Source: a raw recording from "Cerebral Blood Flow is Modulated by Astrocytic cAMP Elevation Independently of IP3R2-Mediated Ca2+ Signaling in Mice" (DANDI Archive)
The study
The authors ask whether raising cAMP in astrocytes, the cells that wrap brain blood vessels, changes vessel diameter, and whether this needs calcium release through IP3R2. In test mice, cortical astrocytes carry bPAC, an enzyme that makes cAMP under blue light.

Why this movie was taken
It is one of many recordings, from the comparison group for the bPAC mice: a male C57BL/6j control, about 10 weeks old, under ketamine-xylazine, given a 3 s blue-light pulse. A one-photon macroscope views somatosensory cortex from above. Left: fluorescence of a red astrocyte calcium indicator, brighter as calcium rises; vessels are dark and single cells are not resolved. Right: smoothed brightness change from the first 14 s (mid-grey none, white brighter, black dimmer; -20% to +20%). Blood volume, movement and bleaching also alter brightness; neither motion nor bleaching is corrected. Blue light is on from 14.2 to 17.2 s; the even flash then is light leaking into the camera. The clip is an excerpt, 0 to 89.4 s, 150 frames, each averaging three raw frames taken at 5 per second (0.6 s per frame). Spatial scale is not recorded; the view may be rotated or mirrored.

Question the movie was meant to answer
In a control mouse, does the astrocyte calcium signal or the vessels' appearance change after blue light, and if so when and where?

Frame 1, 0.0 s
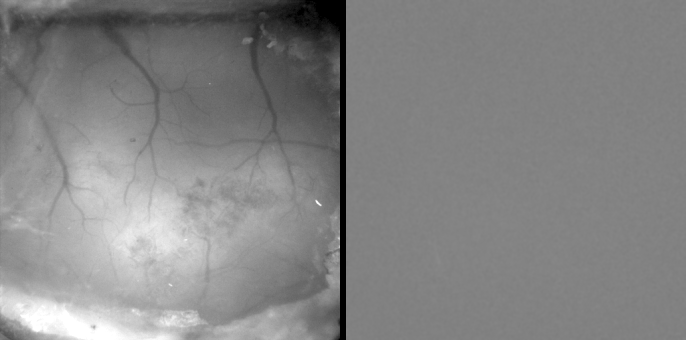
Astrocytes tile this somatosensory cortex, and their endfeet wrap its vessels. Here they report pooled cytosolic calcium through the indicator, while blood absorbs light and leaves the vessels as dark trees. Several thick trunks taper as they branch away from a broad channel along one edge of the window, an arrangement that suggests veins draining to a dural sinus, though flow direction is not visible. In other work, astrocytes raise calcium by releasing it from the endoplasmic reticulum through IP3R2, for instance after noradrenaline arrives, and can influence the tone of vessel muscle. Ketamine-xylazine typically dampens such calcium activity.

The study uses bPAC to raise astrocyte cAMP. This control presumably lacks bPAC, so the pulse tests what blue light does by itself: in other preparations, light has dilated vessels without any opsin, and blue light can alter some red calcium indicators directly.

The cortex is now at rest, 14 s before the light. The change map is almost featureless, so neither tissue nor vessels differ detectably from their pre-light average. The brighter central and lower cortex probably reflects uneven expression, illumination or overlying tissue; it cannot be read as higher calcium.

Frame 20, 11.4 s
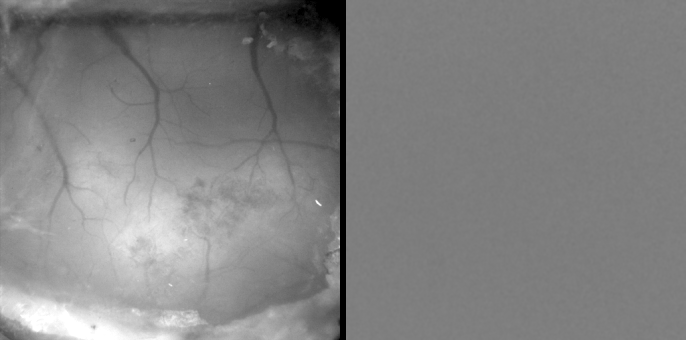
The astrocytes stay at rest through this pre-light stretch: no patch, wave or vessel-bound rise in calcium signal stands out in the change map, and the veins and their fine branches keep the same outline. Summed over many unresolved cells, this does not rule out small calcium events in single processes or endfeet, which would average away, but it does argue against a synchronous surge such as noradrenaline can trigger in awake mice. That quiet probably reflects the anaesthetic in part.

The signal slips by about 1% over the central and lower cortex in these 11 s, but only by about 0.3% over the sinus-like channel and the non-neural lower margin. A lamp fading evenly would lower all three alike, so the loss belongs mostly to the cortex. Slow bleaching of the indicator under the imaging light fits best; falling resting calcium or rising capillary blood volume could look the same. Either way it sets a background slope, near 4-5% a minute over central cortex, against which any later dimming must be judged. The light is still about 3 s away.

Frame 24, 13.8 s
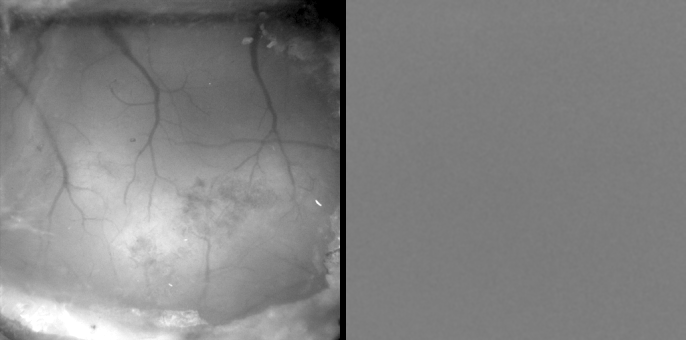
The astrocytes and vessels did not visibly change over these last 2.4 s before the blue light. Pooled astrocyte calcium shows no local rise or spreading wave, and the draining trunks and their thin branches keep their calibre as far as this view can resolve. The change map stays within a percent or so of its pre-light mean, with any faint darkening no larger than the flicker between neighbouring frames and not following the vessel tree.

This tells us that no calcium surge or blood-volume swing large enough to see was already under way in the anaesthetised cortex. A clear departure after the pulse would therefore be hard to blame on a response begun earlier, although a single trial cannot exclude a spontaneous event that happens to coincide. The flash itself will be uninformative because of the leaked light, so the tissue's response can be judged only once the light goes off.

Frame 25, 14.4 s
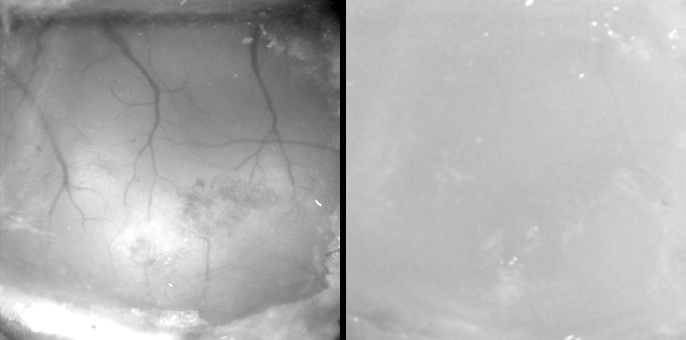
The cortex is now under blue light, and its astrocytes cannot be read for calcium while it lasts. The change map jumps by roughly 10% across the whole window within one 0.6 s frame, including non-neural tissue at the margins. Astrocyte calcium release through IP3R2 usually builds over a second or more and varies between regions, so this step is best explained by light leaking into the camera. Blue-excited fluorescence from the tissue may also contribute, since the fractional gain is so even. The brightest specks and patches mostly lie on surface particles and the window edge, where scattering is likely, so they are not calcium hotspots.

The vessels keep their branching and calibre as far as this view resolves. One draining trunk gains faintly less light than its surroundings, probably because haemoglobin absorbs blue strongly; this is not evidence of dilation. Any real response could still be hidden beneath the flash.

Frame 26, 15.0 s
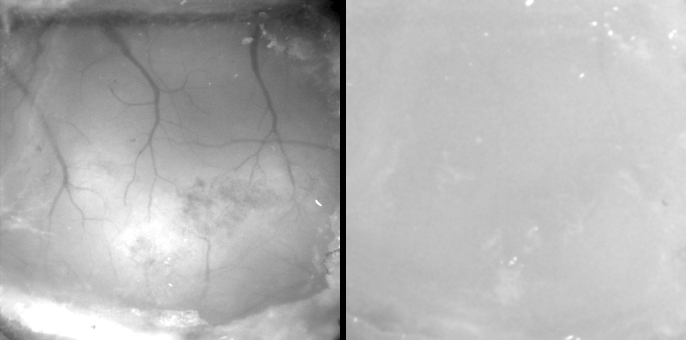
The cortical tissue brightens a little further on top of the leaked light, about a second into the pulse. The signal climbs by about 0.8% over the central and lower cortex, while the sinus-like channel and the non-neural lower margin gain only about 0.1%. A settling lamp or steady leaked light would lift all regions alike, so something in the cortex itself is responding.

Blue light slowly converting the red indicator to a brighter form is the likeliest cause: R-GECO1, one red calcium sensor, does this strongly without any calcium change (PMC3586699), though the sensor here is not named. A weak, synchronous rise in astrocyte calcium cannot yet be excluded. No wave front or vessel-bound pattern appears, and the bright specks and hazy patches keep their places, which supports reading them as fixed scattering features.

The draining trunks and their branches show no visible change in calibre. Light-evoked dilation would probably need longer than this to develop, so its absence here says little yet.

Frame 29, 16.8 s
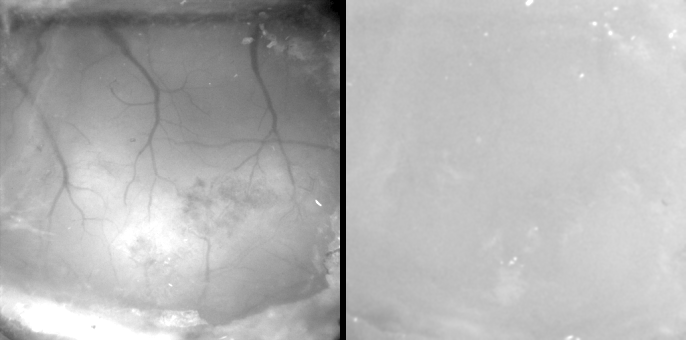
The cortical tissue holds the extra brightness it gained and adds a little more, taking it almost to the end of the pulse. Over the central and lower cortex the signal creeps up by another 0.3% or so, to about 1.2% above its level at light onset, while the sinus-like channel stays flat and the lower margin gains almost nothing. Most of the gain thus came in the first second and then flattened.

A climb that saturates fits an indicator approaching a light-driven balance between its dim and bright forms, probably with leaked light as a constant beneath it. A small pooled calcium rise could follow the same course, but no patch, wave or vessel-bound rise grows within it.

The draining trunks and fine branches keep their calibre as far as this view resolves, so about 2.6 s of blue light has produced no obvious dilation. Slower vascular responses remain possible. Light-off is the sharper test: leaked light should vanish at once, whereas astrocyte calcium or a photoactivated indicator would leave a decaying remainder.

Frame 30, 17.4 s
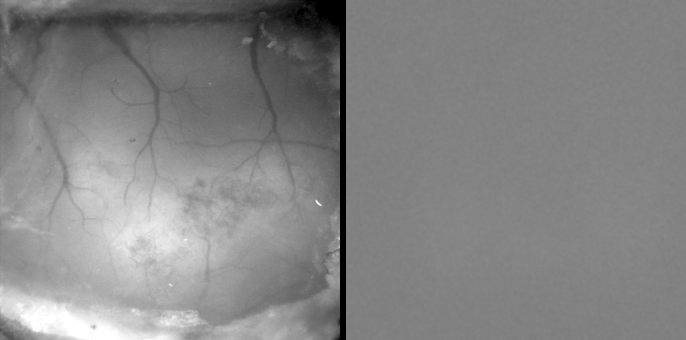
The cortex keeps a small afterglow as the blue light goes off. Nearly all of the 10% plateau vanishes across the whole window within one 0.6 s frame, as leaked light should, and the bright specks go with it, which confirms that they scattered light. Yet the central and lower cortex stays about 1.3% above its level just before the pulse, whereas the sinus-like channel and lower margin keep only about 0.1-0.4%.

That remainder is broad, occupies the same territory that crept upward during the light, and has no wave front or vessel-shaped edge. Leaked light would have left a trace wherever the flash was strong, so a brightened tissue fluorophore, probably photoactivated indicator, is the better reading. In R-GECO1 the light-driven state relaxes with a half-life of roughly 0.6-0.9 s (PMC3586699). Calcium pumped back into stores would probably take longer, so the next second should help tell them apart.

The draining trunks and fine branches keep their calibre, and no vessel-shaped darkening appears. A delayed response, of calcium or of vessel tone, can only be judged from the following seconds.

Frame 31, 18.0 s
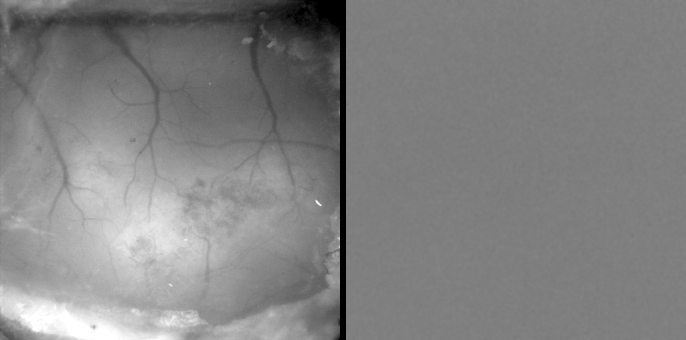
The brightened cortical fluorophore relaxes within this 0.6 s, about 0.8 s after the blue light ended. The signal falls by about 1% over the central and lower cortex but by only about 0.2% over the sinus-like channel and lower margin, so the afterglow is draining from the tissue that held it. Perhaps a third of it remains.

So fast a loss fits photoactivated indicator returning to its dim form, on the sub-second to one-second scale known for R-GECO1. A pooled astrocyte calcium rise would probably outlast it, although a brief, small calcium component cannot be separated.

The draining trunks and fine branches keep their calibre as far as this view resolves, and no vessel-shaped darkening marks extra blood. Astrocyte calcium release and vessel-muscle relaxation can both lag a stimulus by seconds, so later responses remain open.

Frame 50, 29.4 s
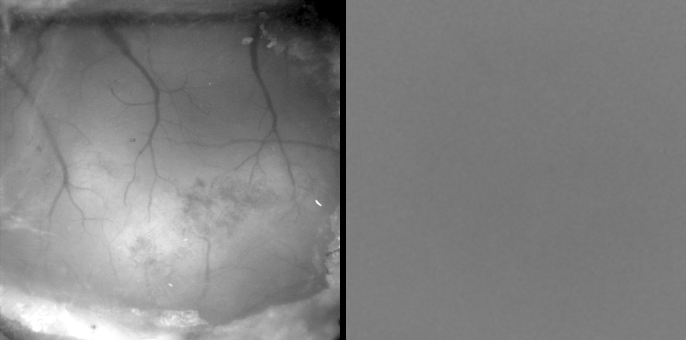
The astrocytes show no calcium rise in the 12 s after light-off. The last trace of the afterglow fades by about 19 s, and from there the pooled signal simply resumes its slow fall, about 1% over the central and lower cortex by 29.4 s and less toward the sinus-like channel. No front, patch edge or vessel-shaped pattern appears.

The rate, near 0.07% a second, is about that of the drift before the pulse, and it is again deepest over cortex. The blue light therefore need not have caused it; continued indicator bleaching is the simplest explanation. A slow rise in capillary blood volume or a fall in resting calcium would look similar and cannot be excluded.

The draining trunks keep their calibre to within about 2-3%, but veins are a weak test: in opsin-free mice, blue light widened surface arterioles and left veins unchanged (PMC5290324). The long, even vessel that crosses the branches of one trunk, possibly an artery, also keeps its width, so a large dilation looks unlikely there; smaller arterioles could still have changed.

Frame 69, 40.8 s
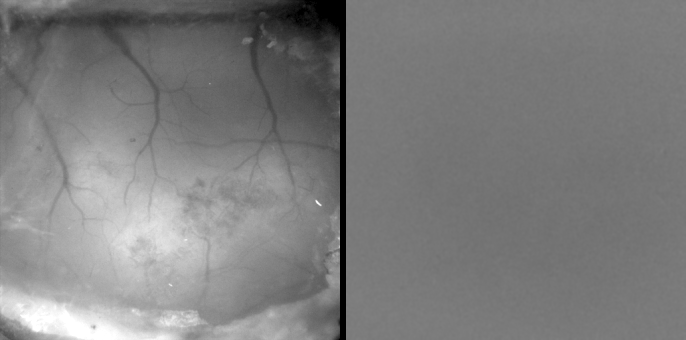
The astrocytes still show no calcium rise, now more than 23 s after light-off. Their pooled signal sinks by a further half percent or so, to roughly 2% down over the central and lower cortex, which remains a little darker than tissue near the sinus-like channel. The loss is several times the frame-to-frame wavering, but it is smooth and has no front, patch edge or vessel-bound pattern.

It proceeds at about the rate seen before the pulse and shows no recovery. That favours indicator bleaching over a brief light-evoked rise in blood volume, which would probably be reversing by now. A slow drift in blood volume under anaesthesia, or a lasting small fall in resting calcium, would look much the same.

The draining trunks and fine branches keep their calibre as far as this view resolves, so no delayed dilation of these large surface vessels has appeared.

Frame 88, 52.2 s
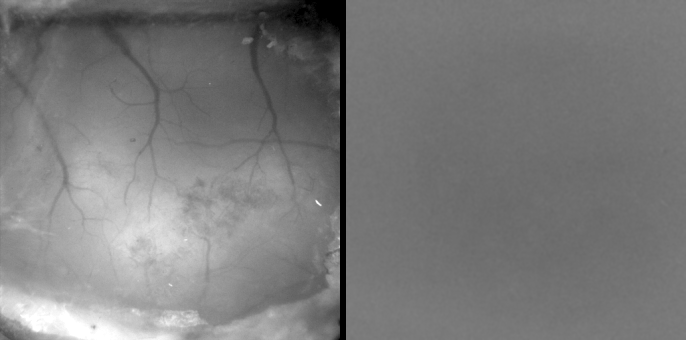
The astrocytes still show no calcium rise, 35 s after light-off. Their pooled signal keeps sinking slowly, by perhaps another half to one percent, to roughly 2.5-3% below the pre-light mean over the central and lower cortex. The loss is gradual, with no sudden step, front or vessel-shaped edge.

The decline is shallower toward the sinus-like channel and over the bright non-neural margin below the cortex. A lamp dimming evenly would lower every region by the same fraction, so that alone does not explain the pattern. Indicator bleaching, strongest where illumination is probably most intense, remains the simplest account. A slow rise in capillary blood volume or a gentle fall in resting astrocyte calcium would also be centred on cortex and cannot be excluded.

The draining trunks and fine branches keep their calibre as far as this view resolves. The continuing drift, without recovery, further weakens a brief light-evoked vascular response as its cause.

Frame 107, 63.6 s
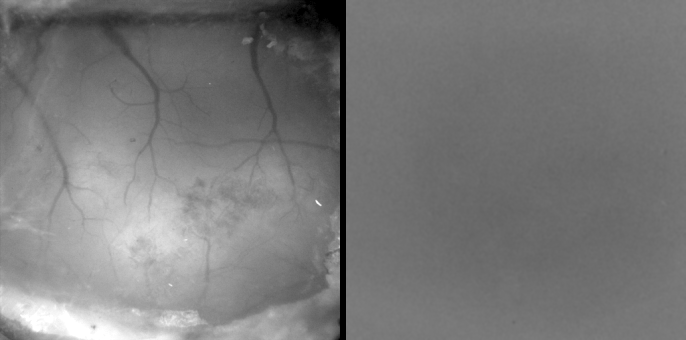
The astrocytes show no calcium rise 46 s after light-off, and their pooled signal falls more slowly in this interval. Over the central and lower cortex it sits roughly 3-3.5% below the pre-light mean, about half a percent lower than 11 s earlier; the slope is about half that of the earlier stretches. No front, patch or vessel-bound pattern appears, and the loss remains shallowest toward the sinus-like channel and the lower margin.

The loss persists without recovery and shows no late acceleration. That fits slow indicator bleaching, probably from the continuous imaging light, better than a transient response to a 3 s pulse. The brief slowing may be a small physiological swing, in capillary blood volume or resting calcium, riding on the drift, and this single trial has no run without blue light to compare.

The draining trunks and fine branches keep their calibre as far as this view resolves, so neither delayed dilation nor constriction is evident in them.

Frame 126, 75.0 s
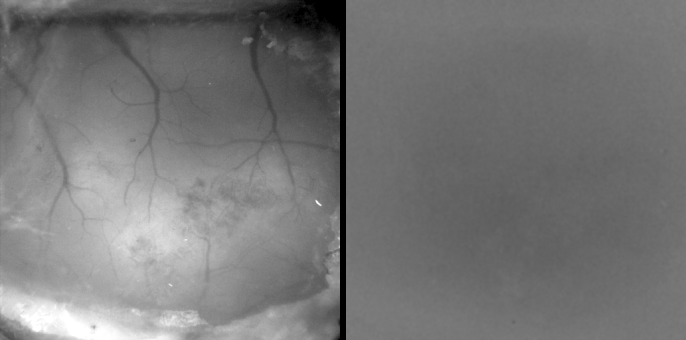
The astrocytes still show no calcium rise, 58 s after light-off. Their pooled signal has sunk by a little under another one percent, to roughly 4-4.5% below the pre-light mean where the loss is deepest. That region is the central and lower cortex, including some of the brightest tissue, as expected if the imaging light is strongest there and bleaches the indicator fastest. The loss deepens gradually and stays shallowest toward the sinus-like channel, so the slowing of the last note was only a lull in the same drift.

The lower cortex now looks faintly mottled. The mottle follows fixed anatomy: the dark patches in the cortex, and very slightly the vessels, lose a tenth or two of a percent less than the tissue around them. Where blood or an opaque patch hides the indicator, there is less fluorescence to bleach, so this pattern supports bleaching and gives no sign of local astrocyte events. The tissue has not measurably moved. A slow rise in capillary blood volume or a fall in resting calcium remains possible.

The draining trunks and fine branches keep their calibre as far as this view resolves.

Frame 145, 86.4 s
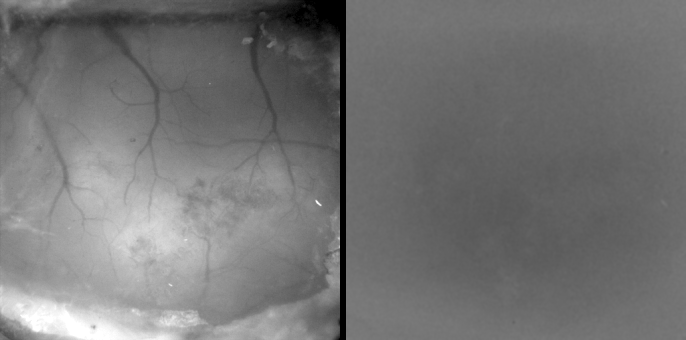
The astrocytes end this stretch, 69 s after light-off, still without a calcium rise. Their pooled signal has slipped by nearly another percent, to about 5-5.5% below the pre-light mean over the central and lower cortex. The drift wavers by about a tenth of a percent between frames but has no step, front or recovery, and remains shallowest toward the sinus-like channel and the lower margin. Slow indicator bleaching is still the simplest cause; a gradual rise in capillary blood volume or fall in resting calcium cannot be separated from it.

The faint mottling in the lower cortex keeps its place and only deepens, with the fixed dark patches still losing least, as expected of tissue features that bleach unequally rather than of astrocyte events.

The draining trunks and fine branches keep their calibre. So in this control trial, the pulse left only a second-long cortical afterglow, probably photoactivated indicator, and no sustained calcium rise or large-vessel change. Responses in single endfeet, small arterioles or during the flash itself remain untested.

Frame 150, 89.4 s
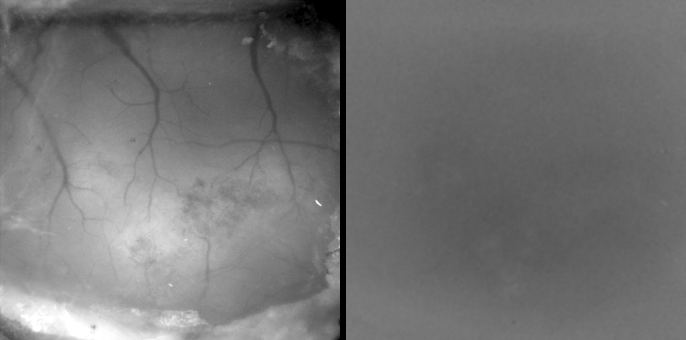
The astrocytes and vessels did not visibly change over these last 3 s, which end 72 s after the blue light. Pooled astrocyte calcium signal stays about 5-5.5% below its pre-light mean over the central and lower cortex, wavering no more than neighbouring frames do, with no patch, wave or vessel-bound rise. The draining trunks and fine branches keep their calibre.

Even the sinus-like channel and the non-neural lower margin now sit roughly 1.5-2% down. Part of the loss is therefore probably not astrocytic: lamp drift, bleaching of background fluorescence or light scattered from neighbouring tissue could lower them. The extra loss over cortex covers almost exactly the territory of the brief afterglow that followed the pulse, which suggests that one fluorophore, probably the indicator, lies behind both. Slow changes in blood volume or resting calcium are not excluded.

In this mouse, then, no sustained calcium rise or large-vessel change followed the pulse. Larger, longer changes in bPAC mice would be harder to blame on blue light alone, though one anaesthetised trial cannot settle that.

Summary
Cortical astrocytes ensheathe vessels with endfeet and, in other work, release calcium through IP3R2 and influence vessel tone. Here their indicator pools calcium signal from many unresolved cells, while blood leaves the vessels dark. From 0 to 13.8 s the anaesthetised cortex was quiet, apart from a slow loss of about 1%, mostly over central and lower cortex. At 14.4 s the whole window brightened by roughly 10% in one frame, non-neural margins included, as leaked light would. During the pulse the cortex alone gained about another 1%, and at 17.4 s it kept about 1.3% after the leak had gone. That afterglow fell by about two-thirds within 0.6 s and was lost by about 19 s. It probably reflects photoactivated indicator, since R-GECO1 does this under blue light with a half-life below a second (PMC3586699). No sustained surge, wave or vessel-bound change followed. The signal sank at about its pre-light rate, to about 3.4% below its pre-light mean over central and lower cortex by 63.6 s and about 5% by 89.4 s, with less loss near the sinus-like channel and lower margin. Indicator bleaching is the simplest explanation; slow changes in blood volume or resting calcium remain possible. The large trunks, probably veins, kept their calibre throughout.

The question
Not in any lasting way. The signal over central and lower cortex did change after blue light, by about 1.3% for roughly a second, but its speed and territory fit an effect of light on the indicator better than astrocyte calcium. No large surface vessel visibly changed. The slow dimming ran at about the same rate, in the same regions, before and after the pulse, so it is not convincingly light-evoked.

The movie answers partly. Frames at 17.4 and 18.0 s show the afterglow and its decay; those from 29.4 to 89.4 s show no delayed rise or vessel change. The same mouse given a 1 s pulse, and two other control mice, showed a similar brief afterglow, while a bPAC mouse rose by about 64%, peaking some 3 s after its 1 s pulse, so a response of that kind would not have been missed here. Veins are a weak test of light-evoked dilation, which spared them in opsin-free mice (PMC5290324). Responses during the flash, in single endfeet or in small arterioles could be missed, and this recording contains no trial without light.

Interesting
The afterglow and the slow dimming share a map, which the leaked light does not. A single fluorophore in the cortex, photoactivated by blue light and bleached by the imaging light, would explain both (moderate confidence); a small, brief calcium rise is the alternative for the first, capillary filling or falling calcium for the second. Repeating the pulse with a calcium-insensitive version of the sensor, with imaging light off between frames, and with haemoglobin reflectance would separate these.

A long, fairly even vessel crosses both branches of one tapering trunk and is paler than the trunks. It could be a pial artery, the vessel type most likely to change tone, or a venous connection (low to moderate confidence). It did not widen noticeably. Flow direction, an arterial wall dye such as Alexa Fluor 633 hydrazide, and two-photon diameter measurements would tell.

Fine, dark, mottled patches interrupt the bright central and lower cortex, keep their places, and dim slightly less than their surroundings. They could be small vessels in the overlying membranes, old bleeding or patchy indicator expression (low confidence in any one; moderate that they are structural rather than calcium events). Plasma-dye angiography and later histology for indicator, iron and reactive astrocytes could distinguish them.

